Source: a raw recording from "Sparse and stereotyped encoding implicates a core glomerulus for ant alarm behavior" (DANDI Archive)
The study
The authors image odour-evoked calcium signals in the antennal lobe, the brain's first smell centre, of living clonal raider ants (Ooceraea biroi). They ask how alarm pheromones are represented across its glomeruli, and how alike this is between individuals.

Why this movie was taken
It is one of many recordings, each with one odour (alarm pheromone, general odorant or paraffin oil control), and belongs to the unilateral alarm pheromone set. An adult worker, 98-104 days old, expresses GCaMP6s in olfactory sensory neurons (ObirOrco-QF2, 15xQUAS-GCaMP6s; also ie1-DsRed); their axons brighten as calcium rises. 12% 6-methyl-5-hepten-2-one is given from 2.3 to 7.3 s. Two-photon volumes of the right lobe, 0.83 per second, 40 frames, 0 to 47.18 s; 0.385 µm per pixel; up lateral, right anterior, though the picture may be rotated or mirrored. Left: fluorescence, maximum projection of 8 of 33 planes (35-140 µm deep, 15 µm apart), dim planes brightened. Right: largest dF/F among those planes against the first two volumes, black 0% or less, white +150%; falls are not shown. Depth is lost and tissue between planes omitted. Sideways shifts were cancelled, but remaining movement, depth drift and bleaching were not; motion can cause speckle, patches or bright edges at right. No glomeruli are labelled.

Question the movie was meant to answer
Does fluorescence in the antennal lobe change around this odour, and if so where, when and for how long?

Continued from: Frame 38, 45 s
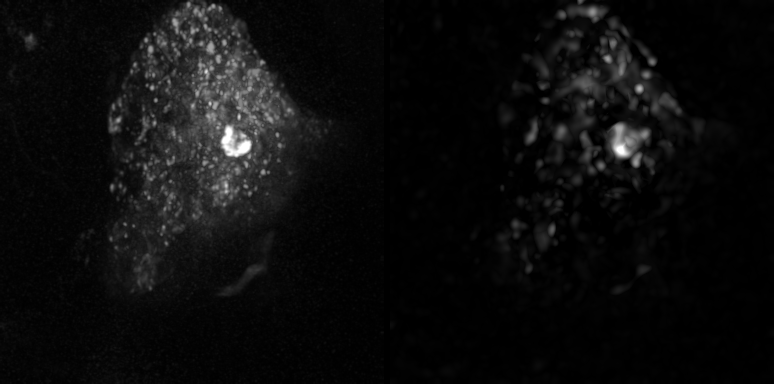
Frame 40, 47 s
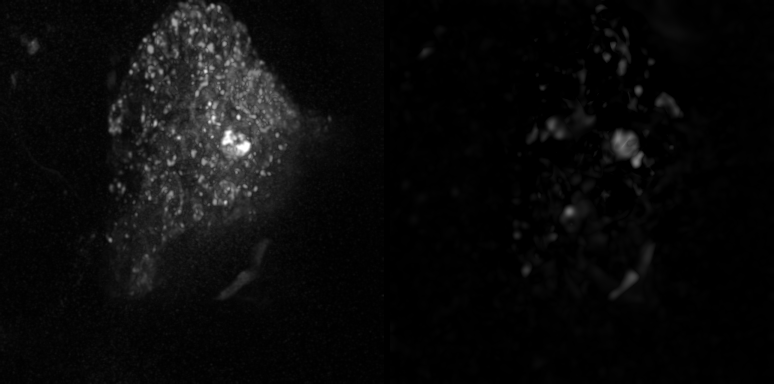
The recording ends with the central glomerulus still holding calcium about 40 s after the ketone stopped. The brain swings back once more: by 47 s most rises have collapsed, the neuropil around the glomerulus is down to about 3%, different grains have come into view and a thin fibre has reappeared posterior to the lobe. The glomerulus breaks into dimmer lobes and falls from about 66% to 33%, yet at a similarly low level of surrounding signal, at 6 to 7 s, it showed only 1 to 2%. Its remaining rise, close to the 36% at 34 s, suggests little clearing of presynaptic calcium between those two comparable moments.

The strand moves first, straightening and gaining a second limb at 46 s while the lobe barely changes. Similar combinations at 28 and 34 s suggest the tissue revisits this depth, probably through a recurring pull or pump.

The rounder patch inside the posterior margin stays raised but now looks double, and a compact posterior-medial spot appears; reshaping and a single volume make displacement likelier. Overall, the central glomerulus is the clearest response, and the posterior-medial pair at 5 to 8 s a weaker candidate.

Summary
Olfactory sensory neurons carry odour information from the antenna to glomeruli, where spikes admit calcium into their terminals and drive transmitter release. GCaMP6s reports this presynaptic input. The ketone (2.3-7.3 s) probably recruits one glomerulus strongly: a rounded profile about 11 µm across in the central-anterior neuropil. It is near baseline through 7 s, rises to about 10% at 8 s while its surroundings stay quiet, passes 35% by 12 s and plateaus near 60 to 70% from about 17 s. It is still raised at 47 s.

Brain movement adds a second, widespread signal from about 10 s. Grains, the ring-like profile and the medial strand change shape together, and movement modulates the glomerulus's apparent amplitude. The tissue swings back toward its starting depth near 28, 34 and 47 s. At 34 and 47 s the surrounding neuropil falls to about 3%, yet the glomerulus keeps about 33 to 36%, against 1 to 2% at 6 to 7 s. Roughly half its plateau therefore survives without the offset.

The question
Yes, with a caution. Fluorescence changes around this odour in one central glomerulus. The rise begins about 6 s after the valve opened, grows after the ketone stops and lasts at least 39 s, with no end seen. Delayed onset is usual here: in related recordings the first five volumes served as baseline and peaks were measured from volumes nine to fourteen (PMC11265976). The rise recurs at the matching site in another recording of this ant with the same ketone, and at a similar place in a second ant. With 4-methyl-3-heptanone in this ant, the site does not stand out from the moving lobe.

The posterior-medial pair, raised from 5 to 8 s, is a weaker candidate: its stronger member fades below 10% by 13 s, while its neighbour lingers to 27 s. No broad recruitment of glomeruli is apparent. Without a paraffin oil trial, and with tissue between planes omitted, an effect of air switching and weak responses elsewhere cannot be excluded.

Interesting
1. The central glomerulus stays loaded long after a 5 s odour. Its axons might keep firing, ketone might linger at the antenna, or calcium might clear slowly. Some fly sensory axon responses also outlast the odour (PMC5960692). I am fairly confident of the response, but not of what prolongs it. Longer recordings, an odour sensor at the antenna and electrical recordings from the sensilla would separate these.

2. Sparse input fits earlier work, in which few of about 500 glomeruli responded to alarm pheromones (PMC11265976). The posterior-medial pair could add a transient channel beside the sustained one. Confidence is low, because its onset coincides with movement. Motion-corrected repeats with odour and oil would test whether it recurs. The rounder posterior patch seen from 33 s is probably not specific to this ketone, since the matching site also brightens with 4-methyl-3-heptanone.

3. The lobe appears to revisit similar depths, while the medial strand often moves separately. Muscle contraction or haemolymph pumping could deform the brain unevenly. I am fairly confident of movement but not of its cause. Faster imaging with simultaneous video of the antennae, mouthparts and abdomen would show what precedes each shift.

